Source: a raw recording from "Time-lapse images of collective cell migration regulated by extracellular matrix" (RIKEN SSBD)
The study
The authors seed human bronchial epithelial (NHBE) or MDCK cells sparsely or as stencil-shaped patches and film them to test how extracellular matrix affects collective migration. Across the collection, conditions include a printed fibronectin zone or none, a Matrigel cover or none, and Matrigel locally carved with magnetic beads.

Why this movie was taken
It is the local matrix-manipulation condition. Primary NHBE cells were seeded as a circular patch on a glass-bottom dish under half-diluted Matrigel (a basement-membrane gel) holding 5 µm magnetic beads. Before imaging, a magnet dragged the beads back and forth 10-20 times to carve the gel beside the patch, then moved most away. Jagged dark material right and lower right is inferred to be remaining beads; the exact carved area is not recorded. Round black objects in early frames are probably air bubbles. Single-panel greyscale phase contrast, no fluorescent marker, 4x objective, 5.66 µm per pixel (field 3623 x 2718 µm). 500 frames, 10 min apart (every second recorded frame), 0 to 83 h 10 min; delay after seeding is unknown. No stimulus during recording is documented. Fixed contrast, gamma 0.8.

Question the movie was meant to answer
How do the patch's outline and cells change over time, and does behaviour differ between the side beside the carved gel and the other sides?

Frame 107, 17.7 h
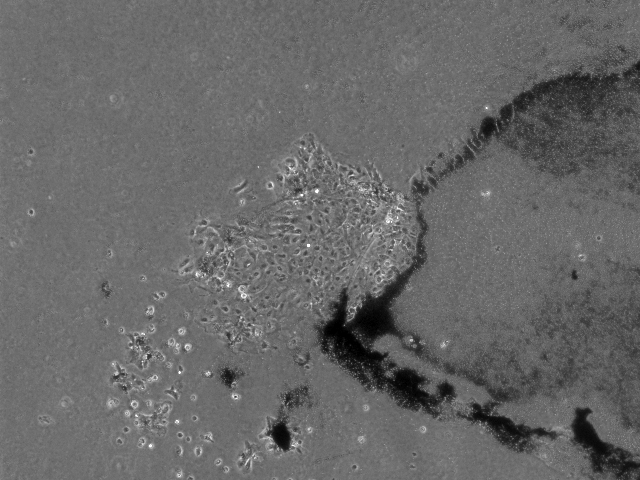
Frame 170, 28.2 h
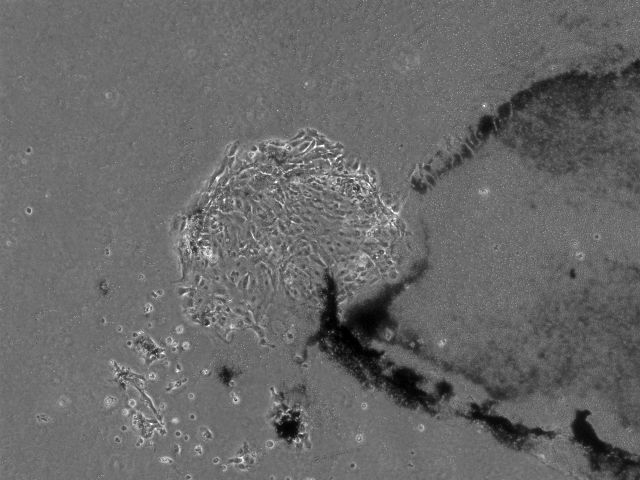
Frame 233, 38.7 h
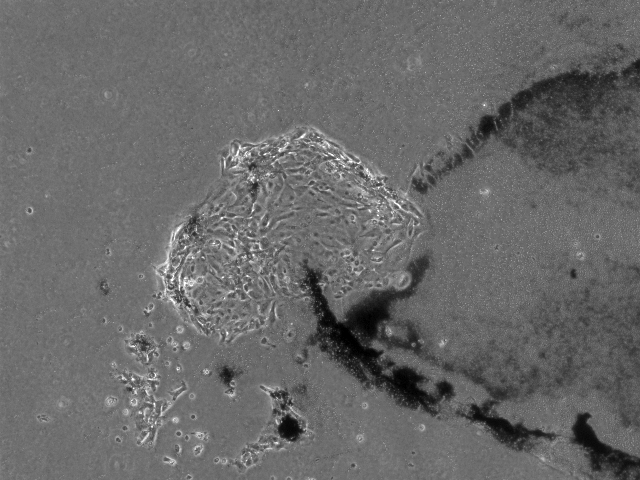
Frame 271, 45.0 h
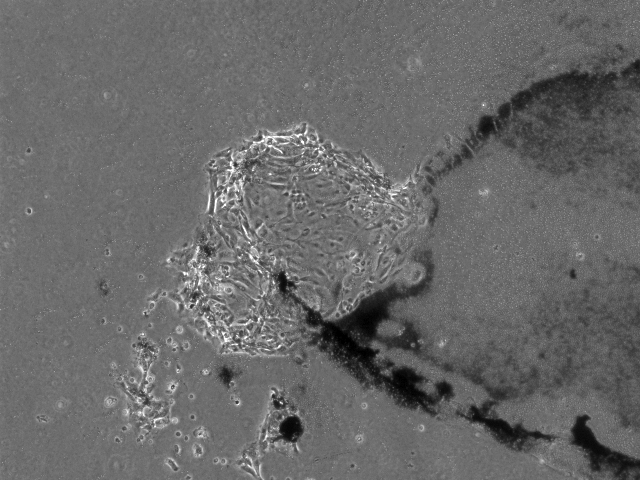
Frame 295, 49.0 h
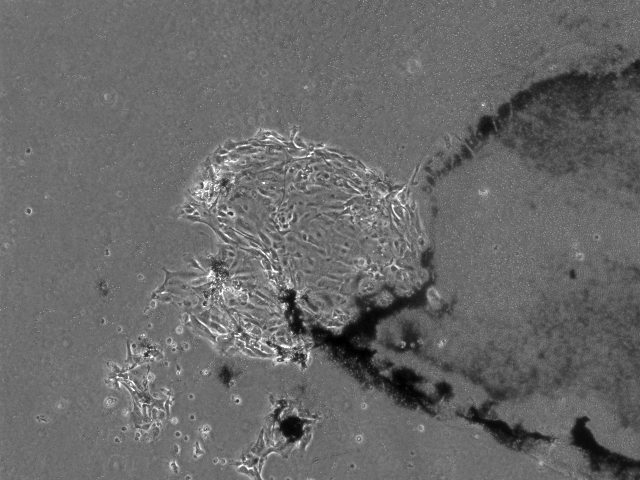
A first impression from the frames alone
The dark bead border sharpens when cells press, fades when they leave and returns when they come back. Seen: the line beside the cells becomes dark, compact and bowed at about 12-24 h, becomes diffuse and largely disappears at about 26-33 h after the front withdraws, and a dark border reappears along the rim at about 47-54 h. The stretch farther up, away from cells, stays sharp throughout. The bow does not visibly spring back as the line fades. Inference: cells actively maintain the compacted border, while the underlying gel deformation is plastic. Fading could mean beads disperse, lift out of focus or are carried to the wedge. The quiet upper stretch serves as an internal control against focus drift across the whole field.

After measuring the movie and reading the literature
Cells bulldoze a dark rim that later thins
In one movie, a pushing cell patch appears to sweep loose beads into a dark rim that mostly fades when the cells back off, and renewed contact does not rebuild the middle of the rim.

What failed comes first. 'Darkness follows contact' does not hold across this movie: four of four correlations are not significant, and on renewed contact only 12 of 60 rows of the middle arc regain 80% of their earlier darkness while 40 of 60 stay under half. Twenty neighbouring rows never fade to half. Replicates, bead z-stacks and labelled gel are unavailable, so causes are untested.

What holds, in one rim of one movie: between 10 and 21 h the border advances with the bronchial-cell front in 60 of 60 rows (median 119 um, up to about 190 um) and darkens in 50 of 60; 51 of 60 then fade below half by 31-33 h. Rows are neighbouring samples of one event. The summed loss is 63% without widening. Bead line beyond x=445 stays within 8%, excluding field-wide focus or lamp drift; nearer the cells the same line is disturbed when they reach it. The later rim is mainly dark material arriving from the wedge below.

The most economical reading is sweeping of loose beads rather than bending of a gel wall. Registered patches just ahead of the rim stay within 1 um, in a test that recovers injected shifts of 0.5 px. Dots in the middle strip that the rim crossed are not found afterwards, while an untouched strip keeps them. Counter-evidence: dots persist in an upper strip that may lie partly ahead of the rim, and only 31 of 56 individually tracked dots stay within half a pixel, although the median shift is near zero. If dots sit on the glass, they cannot report gel motion above. So plastic gel deformation is not needed, but not excluded.

How the rim fades is open. One dark clump separates from it and moves about 60-75 um rearward among retreating cells. It is the only such clump of three tracks in that window, and carries about 8% of the lost darkness. Rearward carriage occurs once at most and does not explain the fade. Bead lifting out of the single focal plane is at least as likely, and phase darkness is not a bead count.

The paper uses this condition to show that colonies follow carved gel; the passages read do not mention the rim, though the Fig. 6a caption suggests it is visible. The nearest work opened shows spreading aggregates clearing and ingesting microparticles at their edge. What is left as new is small: a pushed rim under gel that thins after retreat and is mostly not rebuilt by contact.

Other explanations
Gel wall bowed plastically (about 0.25 as main cause of the bow): for, no spring-back; against, no movement ahead in a test that detects 0.5 px and loss of dots in the traversed strip. Not excluded above focus or if dots are on glass.
Lifting out of focus as the front leaves (about 0.4 as a main contributor to the fade): darkness lost without widening and a blurred look; no direct test possible.
Thinly scattered beads below detection (about 0.2): no widening, but a faint grey spread behind the line would be missed by the front-to-rim measure.
Transport along the arc (about 0.15 for the fade): y265-285 goes 352, 256, 303 while the middle loses 278, so no matching gain. It is the likely source of the LATER rim.
Phase halo of the cell edge (<0.1): the line predates contact, persists after retreat and is weak on renewed contact.
Global focus or lamp drift (<0.03): control and gel texture steady.

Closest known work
Nearest opened: PMC5691206 (first 12,000 characters): aggregates spreading on particle-coated glass clear particles by uptake at the periphery and form a dark aureole. Same: a collective front clears loose particles and darkness gathers at the edge. Different: 0.2-1 um particles, mouse sarcoma cells, no gel cover, uptake shown by confocal; here 5 um beads, rim outside the cells, fading after retreat, uptake not shown.
PMC8239002 (opened): same experiment; cells carve and weaken Matrigel; no rim analysis in the passages read.
Search openings only, not opened: PMC6175826 (matrix plasticity, single cancer cells), PMC2195451 (phagokinetic-track assay), PMC10721650 (plastic gels, endothelium).
Left as new: only that a pushed rim under a gel thins after the front backs off and is not rebuilt by contact in most middle rows, in one movie.

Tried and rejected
Whole-span contact-darkness correlation: not significant in 4 of 4 blocks. The -0.80 within 20-33 h at y245-265 is two slow trends in one event. Line widening: not seen. Matching gain in the neighbouring rim: not seen. A first clump tracker found nothing, including the visible clump, so its zero was discarded; the repaired tracker finds that clump and no other rearward one. Single-dot tracking: 31 of 56 within 0.5 px, too noisy to stand alone. Could processing make the result? The movie is a single-plane phase projection with every second frame, gamma and 8-bit levels. Drift correction, 3-frame means and row medians cannot create the rim changes, which are visible in uncorrected frames, but the single plane can turn bead lifting into apparent loss, and saturation in the wedge makes its mass unreliable. Literature searches on bead rims gave no direct match.

